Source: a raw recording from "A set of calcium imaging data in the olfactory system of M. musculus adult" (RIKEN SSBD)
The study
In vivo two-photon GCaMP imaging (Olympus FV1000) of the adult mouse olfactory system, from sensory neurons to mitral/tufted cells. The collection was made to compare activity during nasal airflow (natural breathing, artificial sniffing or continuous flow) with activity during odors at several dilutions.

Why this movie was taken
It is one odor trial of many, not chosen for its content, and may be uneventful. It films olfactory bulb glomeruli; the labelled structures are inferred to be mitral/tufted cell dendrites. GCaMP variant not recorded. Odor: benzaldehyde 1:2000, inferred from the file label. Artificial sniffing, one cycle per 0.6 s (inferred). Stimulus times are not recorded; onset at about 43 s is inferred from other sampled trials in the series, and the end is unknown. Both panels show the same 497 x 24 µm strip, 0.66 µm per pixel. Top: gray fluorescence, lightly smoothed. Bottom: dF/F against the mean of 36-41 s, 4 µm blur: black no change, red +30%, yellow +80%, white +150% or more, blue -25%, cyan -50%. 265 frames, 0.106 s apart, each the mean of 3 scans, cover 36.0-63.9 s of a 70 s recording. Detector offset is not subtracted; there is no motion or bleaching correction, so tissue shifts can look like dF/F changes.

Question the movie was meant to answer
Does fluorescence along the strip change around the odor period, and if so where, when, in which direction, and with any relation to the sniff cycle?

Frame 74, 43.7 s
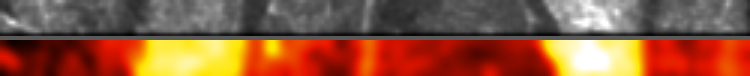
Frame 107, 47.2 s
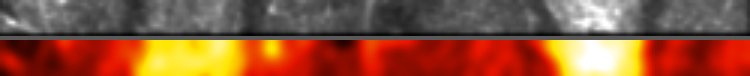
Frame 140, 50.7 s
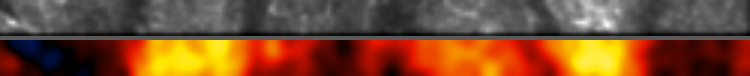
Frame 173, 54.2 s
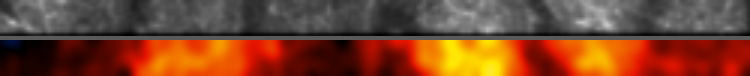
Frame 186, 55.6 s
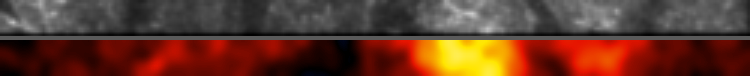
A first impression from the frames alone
Weak early response, slow climb during odor, then high calcium for at least 8 s after the early responders end. Seen: this tuft is near baseline at 43.4-43.5 s, reaches about 35-40% by 44.0-44.5 s and settles near 30%. It climbs after 48.4 s, overtakes the early responders by about 53.5 s, and stays at about 80-100% to 63.9 s. Its neighbours decay with time constants of about 0.4-0.5 s, so slow indicator decay alone is a poor explanation if the indicator is the same. Established: post-odor activity exists in the bulb. Less expected is a ramp lasting several seconds, opposite in direction to the adapting glomeruli under the same odor. Inference: growing recurrent excitation in the tuft, disinhibition as neighbours adapt, odor retained in mucus near one receptor population, or coincident spontaneous activity. A companion trial of the field with increased airflow does not show this late response.

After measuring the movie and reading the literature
A smell response that grows and outlasts its neighbours
In one mouse smell trial, one of the brain's smell-processing clusters responded weakly at first, grew while two strong neighbours faded, and stayed highly active for at least 8 seconds after they switched off.

What cannot be tested comes first: this is one glomerulus in one odor trial, without a repeat, stimulus trace or sensory-axon imaging, so the cause is open. What can be tested is whether the event is real, and it is.

Glomeruli in the mouse olfactory bulb usually meet a steady odor with a quick rise, then habituation. Two glomeruli here do that. They rise at 43.4 s, lose about half their signal over 11 s, and from 55.1 s collapse with time constants of 0.42 and 0.53 s. A third, lying between them, starts about 0.2 s later, reaches about 35%, stays near 27% for four seconds, then climbs from about 48.4 s. It is near 68% when the others stop, goes on to 86-94%, and is still at 85% when the excerpt ends at 63.9 s. In 1 of 1 airflow movies it does not change, while its strong neighbour nearly doubles.

Lateral shifts are at most 0.18 pixel and other structures keep their appearance. The whole tuft brightens, and the dark gap beside it does not follow. Averaging three scans cannot make a ramp lasting seconds. Axial movement of this tuft alone is unlikely but not excluded.

Two finer points were checked, and both limit the interpretation. The tuft keeps a sniff rhythm after the others fall silent, but airflow alone gives this glomerulus a rhythm of equal fractional size, and in the last four seconds it is not above noise. The rhythm therefore does not prove continuing odor input. Its phase does stay at the odor-period value, about 50 degrees, rather than the airflow value near 120, a weak point in favour. Second, the largest two-cycle rise falls as the neighbours stop, in 6 of 6 binnings, as disinhibition predicts; but a nearly equal rise at 60 s has no apparent trigger.

I favour slowly building and slowly clearing drive to this glomerulus, at about 45%. Circuit rebound, a self-sustaining depolarisation and coincident activity remain live.

The first reader called the opposite trend less expected. PMC8059884, the nearest paper I opened, already reports slow facilitating input, prolonged decay after odor, and slow growth in weak glomeruli as strong ones adapt. OFF responses are in print too, and a bulb afterimage paper could not be opened. Left as new is only the combination in one glomerulus: a ramp during a long odor, then its highest signal held for at least eight seconds. The source paper, unread, may show this trial.

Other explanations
1. Disinhibition or circuit rebound as early glomeruli adapt and stop: about 22%. For: ramp mirrors their decline; largest two-cycle rise at their offset, 6 of 6 binnings. Against: the early glomeruli were already declining for about 4 s while this one stayed flat; no fading over 56-60 s; a similar rise at 60 s needs no offset. Published OFF responses are mostly in juxtaglomerular cells and described as transient. 
2. Self-sustaining intraglomerular depolarisation: about 15%. For: mostly tonic plateau, rhythm no stronger than airflow alone gives. Against: slow ramp rather than a switch; limited recurrent excitation in slices. 
3. Coincident spontaneous or brain-state activity: about 12%. For: one trial, bump at 60 s without apparent stimulus. Against: flat before odor and throughout the airflow movie. 
4. Odor still present, neighbours ended for another reason: about 4%; no stimulus trace exists. Against: two separated glomeruli and weaker regions fell together. 
5. Motion, focus, bleaching, scatter, or slow indicator: about 2%. Lateral shifts tiny, other structures unchanged, adjacent gap falls after offset, neighbours decay in 0.4-0.5 s. Axial movement limited to this tuft is not excluded without a structural channel.

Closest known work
Nearest opened: PMC8059884 (passages). Glutamate and calcium on mitral/tufted dendrites: slow facilitating rises, prolonged increases returning slowly after odor offset, and, at higher concentration, adaptation in strong glomeruli with slowly increasing responses recruited in weak ones. Same: opposite slow trends under one odor. Differs: 2-4 s odors against about 12 s here; no passage read shows both a ramp during odor and an 8 s plateau in one glomerulus. That combination is all that is left as new.
PMC3578271 (opened): OFF responses in 3% of responding juxtaglomerular cells and 2% of glomerular regions, latency tracking odor duration. Same: rise at odor end. Differs: no ramp during odor.
PMC5951802 (opened): glomeruli on average rise fast then habituate until offset; opposite to this one.
PMC8664379 (opened): limited recurrent excitation within glomeruli.
PMC4585128 (opened), PMC11908152 (opened), PMC6367436 (opened), PMC8127944 (opened), PMC8369031 (opened), PMC4672005 (opened): passages read do not report this combination. PMC4219419 opened, no match.
PMC3761593, Patterson 2013, odor afterimage: tried, not open; title seen in reference lists. It could anticipate the persistence.

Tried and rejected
Rejected: lateral tissue motion, saturation and repeated frames, scattered light, one process alone switching on, sniff-linked motion as sole source of the rhythm.
Withdrawn after checking: post-odor sniff locking as evidence of continuing odor input, because airflow alone gives equal fractional locking.
Not upheld as firm: an OFF step (a 60 s rise is nearly as large).
Projection, averaging, excerpting: each frame averages 3 scans (0.106 s, about 5.7 frames per sniff), far too fast to create a ramp lasting seconds, though it smooths onset latency. Dividing by the 36-41 s baseline sets the dF/F size but not direction, and the brightening is plain in raw gray. One optical strip 24 um wide sees only a slice of each glomerulus. The excerpt ends at 63.9 of 70 s, so 8 s is only a lower bound and the decay is unseen.
Not pursued: a small structure left of the tuft (x 386-402) climbing from about 56 s to 1.1 by 64 s; identity unknown. Failed scripts: a check and part of 34, redone in 16 and 35. Searches ran out at a check.

